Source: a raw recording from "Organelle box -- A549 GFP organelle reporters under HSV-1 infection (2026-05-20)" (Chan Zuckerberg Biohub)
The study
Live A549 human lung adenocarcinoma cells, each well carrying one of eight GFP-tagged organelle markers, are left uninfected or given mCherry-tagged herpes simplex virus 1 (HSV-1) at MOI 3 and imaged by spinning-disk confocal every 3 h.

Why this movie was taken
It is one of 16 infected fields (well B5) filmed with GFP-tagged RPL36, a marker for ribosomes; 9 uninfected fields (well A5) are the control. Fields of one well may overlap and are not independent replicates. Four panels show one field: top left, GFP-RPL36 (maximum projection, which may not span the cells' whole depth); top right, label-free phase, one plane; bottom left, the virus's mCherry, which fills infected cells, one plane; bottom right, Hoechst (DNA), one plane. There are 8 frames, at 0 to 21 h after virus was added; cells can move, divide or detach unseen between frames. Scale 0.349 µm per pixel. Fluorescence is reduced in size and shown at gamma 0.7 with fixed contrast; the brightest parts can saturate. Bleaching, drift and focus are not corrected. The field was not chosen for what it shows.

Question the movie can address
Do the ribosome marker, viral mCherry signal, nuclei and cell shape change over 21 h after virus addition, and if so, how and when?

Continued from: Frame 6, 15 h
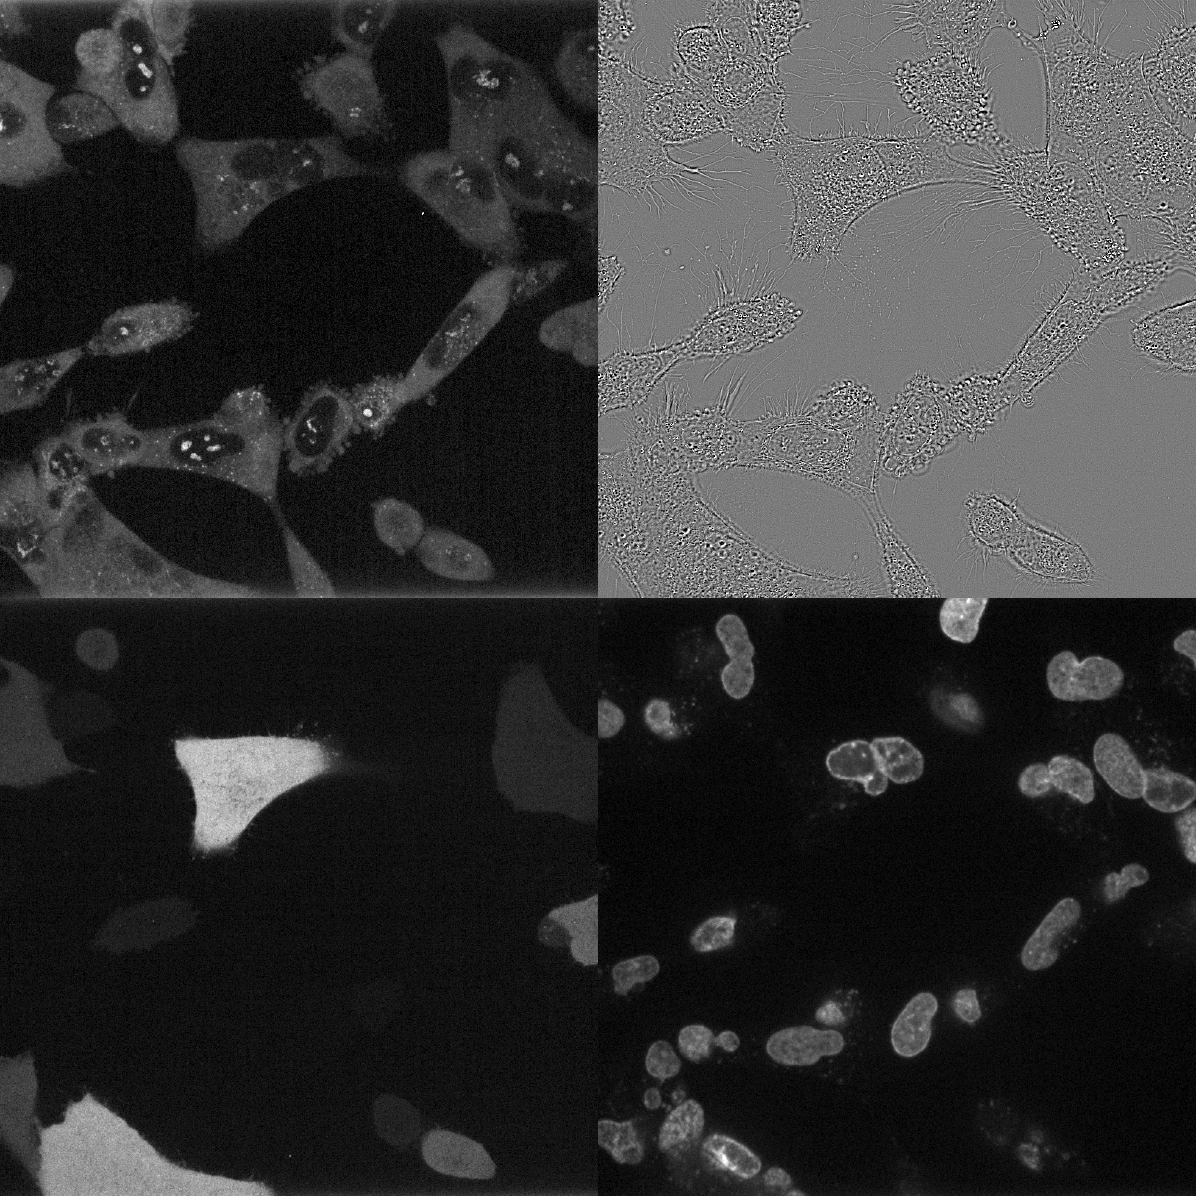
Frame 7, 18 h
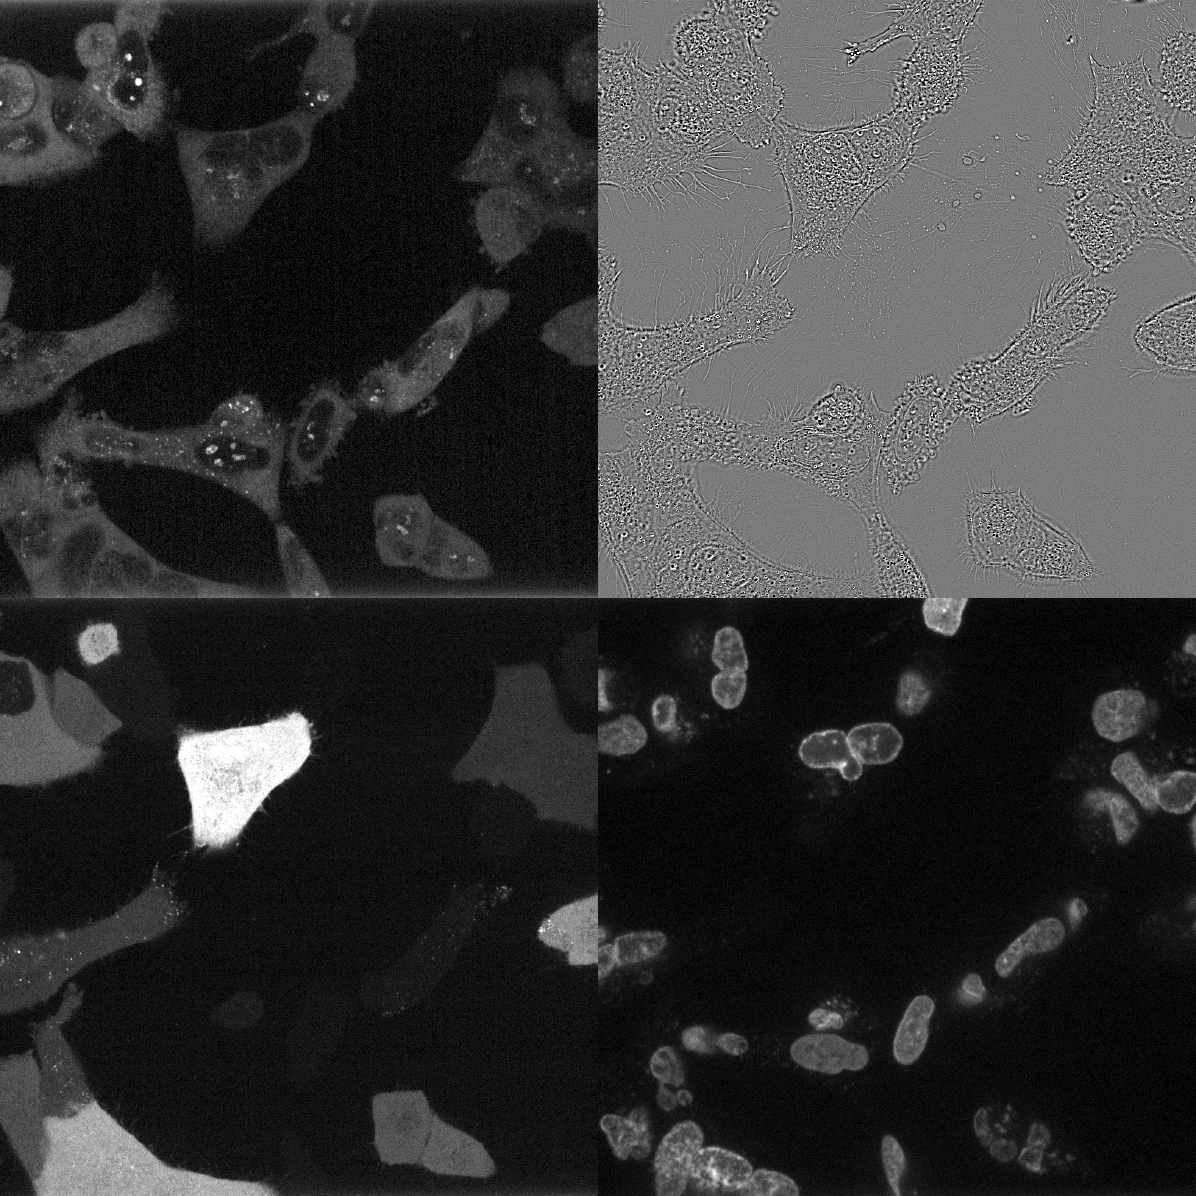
Infection has reached most of the field, and some infected cells now probably share cytoplasm with their neighbours. At left, the elongated positive cell and its mCherry-negative neighbour have become one continuous mCherry-filled body with nuclei side by side. At upper right, the positive cell and the neighbour that was still at background at 15 h now form one sheet of uniform mCherry over three nuclei, with no step where their border lay. Both suggest fusion, though overlap or equal new synthesis is possible. In the lower-right pair, mCherry was unequal and is now similar, yet a visible boundary persists, so separate synthesis is at least as likely as a narrow connection.

That pair has flattened, and its Hoechst is visible again in pale, lobed nuclei, supporting out-of-plane rounding at 15 h rather than complete chromatin loss. With the left cell also respread, blebbing was not a one-way path to death.

In the upper-right sheet, the nuclei positive since 15 h have lost much of their nucleolar RPL36, while the newly included one keeps a dimmer nucleolus; the binucleate cell's second nucleus has lost its foci. A nearly negative lower-centre cell keeps bright nucleoli. This strengthens the proposed order.

Several less bright positive cells now carry mCherry puncta, possibly virus particles or tagged protein in endosomes.

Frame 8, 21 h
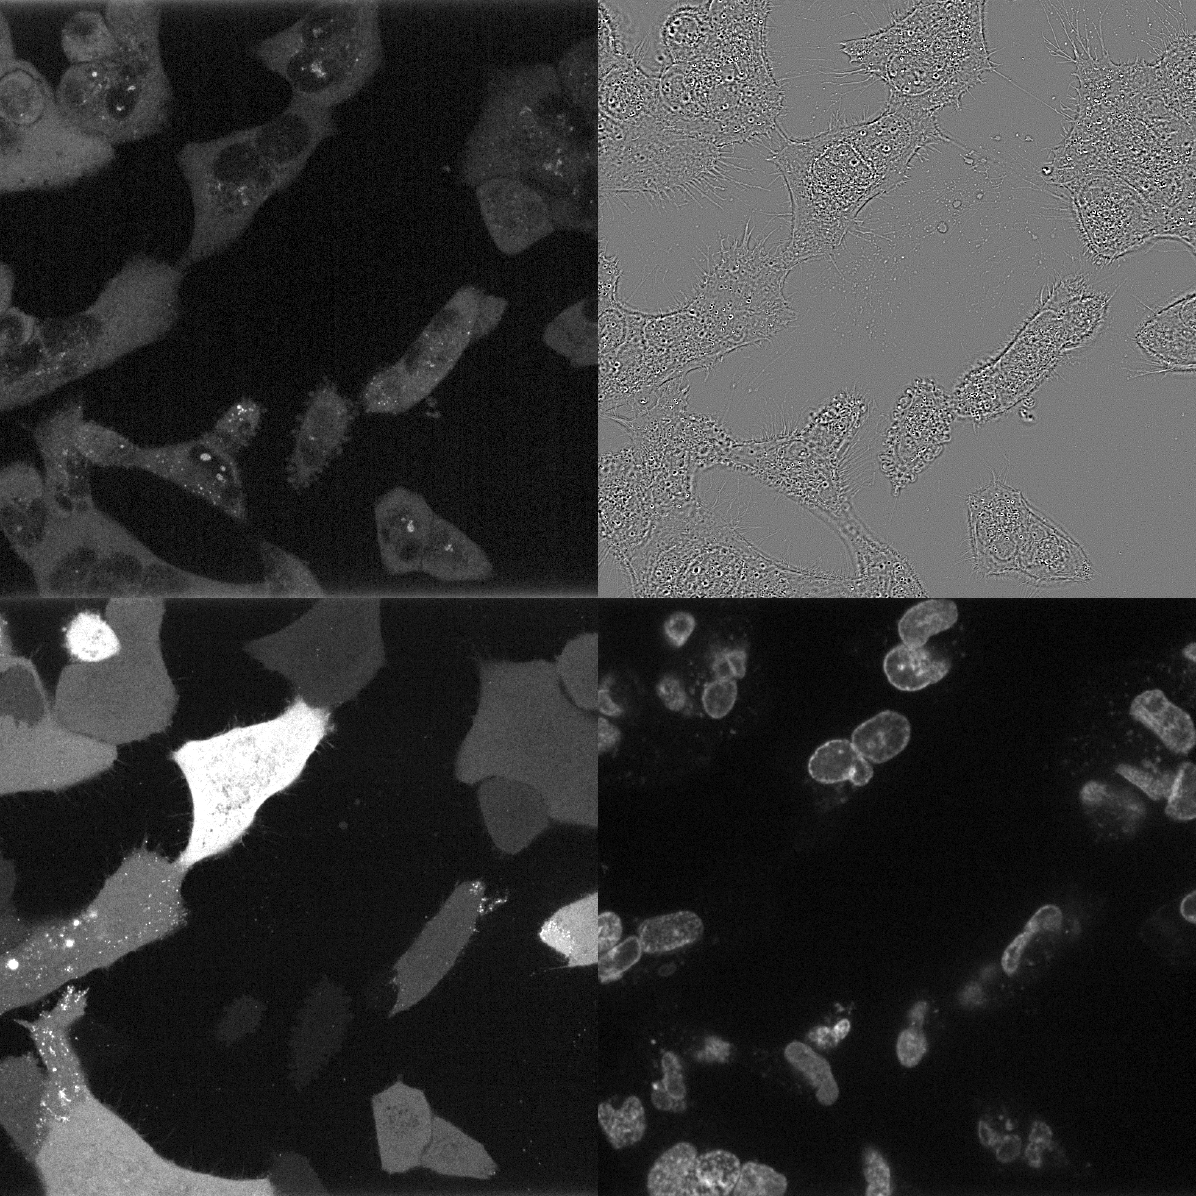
Viral mCherry now fills nearly every cell, partly because late starters are making viral protein and partly, probably, because neighbours are still merging. The spread upper-left cell was near background at 18 h beside a much brighter neighbour; the two now have the same mCherry level with no step at their former border, suggesting fusion. The top-centre cell also shows two touching nuclei in uniform mCherry, up from a trace, so fusion or a joint late start is possible there. One of its nuclei has Hoechst at the rim yet keeps RPL36-rich nucleoli. The blebbed oval cell has risen from a trace to weak signal and has largely lost its nucleolar contrast, but it has also contracted, so overlying cytoplasm may hide them. The lower-centre cell shows no mCherry above background and keeps compact, bright nucleoli, again consistent with disruption following mCherry.

Fusion is not automatic: the bright binucleate cell touches neighbours at both ends, yet mCherry drops sharply at each contact. The boundary in the lower-right pair also persists, weakening the case for a connection.

mCherry puncta have multiplied at the tips of processes and enlarged inside the left cell. The former could be virions leaving or being taken up, the latter endosomal or aggregated protein. No clear lysis is visible by 21 h.

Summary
HSV-1 depends on host ribosomes, whose large subunits are assembled in nucleoli before export. At 0–3 h, GFP-RPL36 marked bright nucleoli, dark nucleoplasm and a broad cytoplasmic pool, with no detectable viral mCherry. By 6 h many cells had contracted, blebbed and separated, still without mCherry.

Two cells became faintly positive at 9 h, with indistinct nucleoli, and a third showed a trace. They brightened through 12–15 h as more cells joined them. In the binucleate cell, one nucleus had rim chromatin and no bright nucleoli at 12 h; the second followed, with pale chromatin by 15 h and its RPL36 foci gone by 18 h, probably as replication compartments expanded. Positive cells then appeared to merge with dimmer or negative neighbours, at left and upper right by 18 h and at upper left by 21 h.

mCherry covered about 7% of the cell area at 9 h, 41% at 15 h and 88% at 21 h, at very different levels, and puncta multiplied at process tips. The remaining cells stayed attached without clear lysis. Staggered onset could reflect variable entry, slow gene expression, fusion or secondary spread, which the movie cannot fully separate.

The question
Yes, all four features change, and uninfected fields do not follow the same course. Cell shape changes first: cell cover fell from 70% to 57% by 6 h and 36% by 21 h, while in three uninfected fields it rose from 66–78% to 91–97%, without comparable blebbing. Two other infected fields also lost cover. mCherry appears from 9 h, and the earliest cells show weak nucleoli and rim chromatin at 12–15 h. Uninfected cells keep bright nucleoli to 21 h and show no such rim pattern. Nucleoli in the second binucleate nucleus and the upper-right cell fade after mCherry appears, in line with the nucleolar disassembly known in HSV-1 infection (PMC13757682). The link is not strict: the lower-right pair retains RPL36 patches at 21 h despite long-standing mCherry. Cytoplasmic RPL36 dims by about a third, against 9–23% in the uninfected fields, and Hoechst by about 57% against 33–41%; bleaching explains part of both, and focus, cell shape and display scaling limit the rest. The wells were one infected and one uninfected, so virus is strongly implicated but not proved.

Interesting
1. Contraction and blebbing precede detectable mCherry and can reverse (6–18 h). Uninfected fields filmed the same way spread instead, so light alone is an unlikely cause. This could be an early actomyosin response to virus or to the inoculum. I am confident of the timing, moderately so of the link to virus exposure. Compare mock inoculum and UV-inactivated virus, then inhibit ROCK.

2. Neighbours seem to fuse. At upper right (15–18 h) and upper left (18–21 h), a sharp mCherry step between two cells became one uniform level, and the binucleate cell held two nuclei at different stages at 12 h. The lower-edge cell's mCherry already spanned three nuclei at 9 h. Other contacts keep sharp steps, so only some pairs merge. Confidence is moderate, because cells can overlap unseen over 3 h. Mix differently labelled cells, image every few minutes with a membrane marker, and use a fusion-defective gB or gH mutant.

3. Nucleoli respond unevenly. The lower-centre cell, without mCherry above background, keeps a few compact RPL36 bodies at 21 h. The upper-left and top-centre cells that became clearly positive only then also keep theirs, probably because they were reached late, but the lower-right pair is a real exception. Compact bodies could indicate reduced rRNA transcription, and retained patches stalled assembly; in other work HSV-1 nuclear aggregates sequester ribosome-biogenesis factors (PMC12204162). Confidence is low. Stain ICP4, ICP8, fibrillarin and nucleolin, and measure new rRNA in single cells.

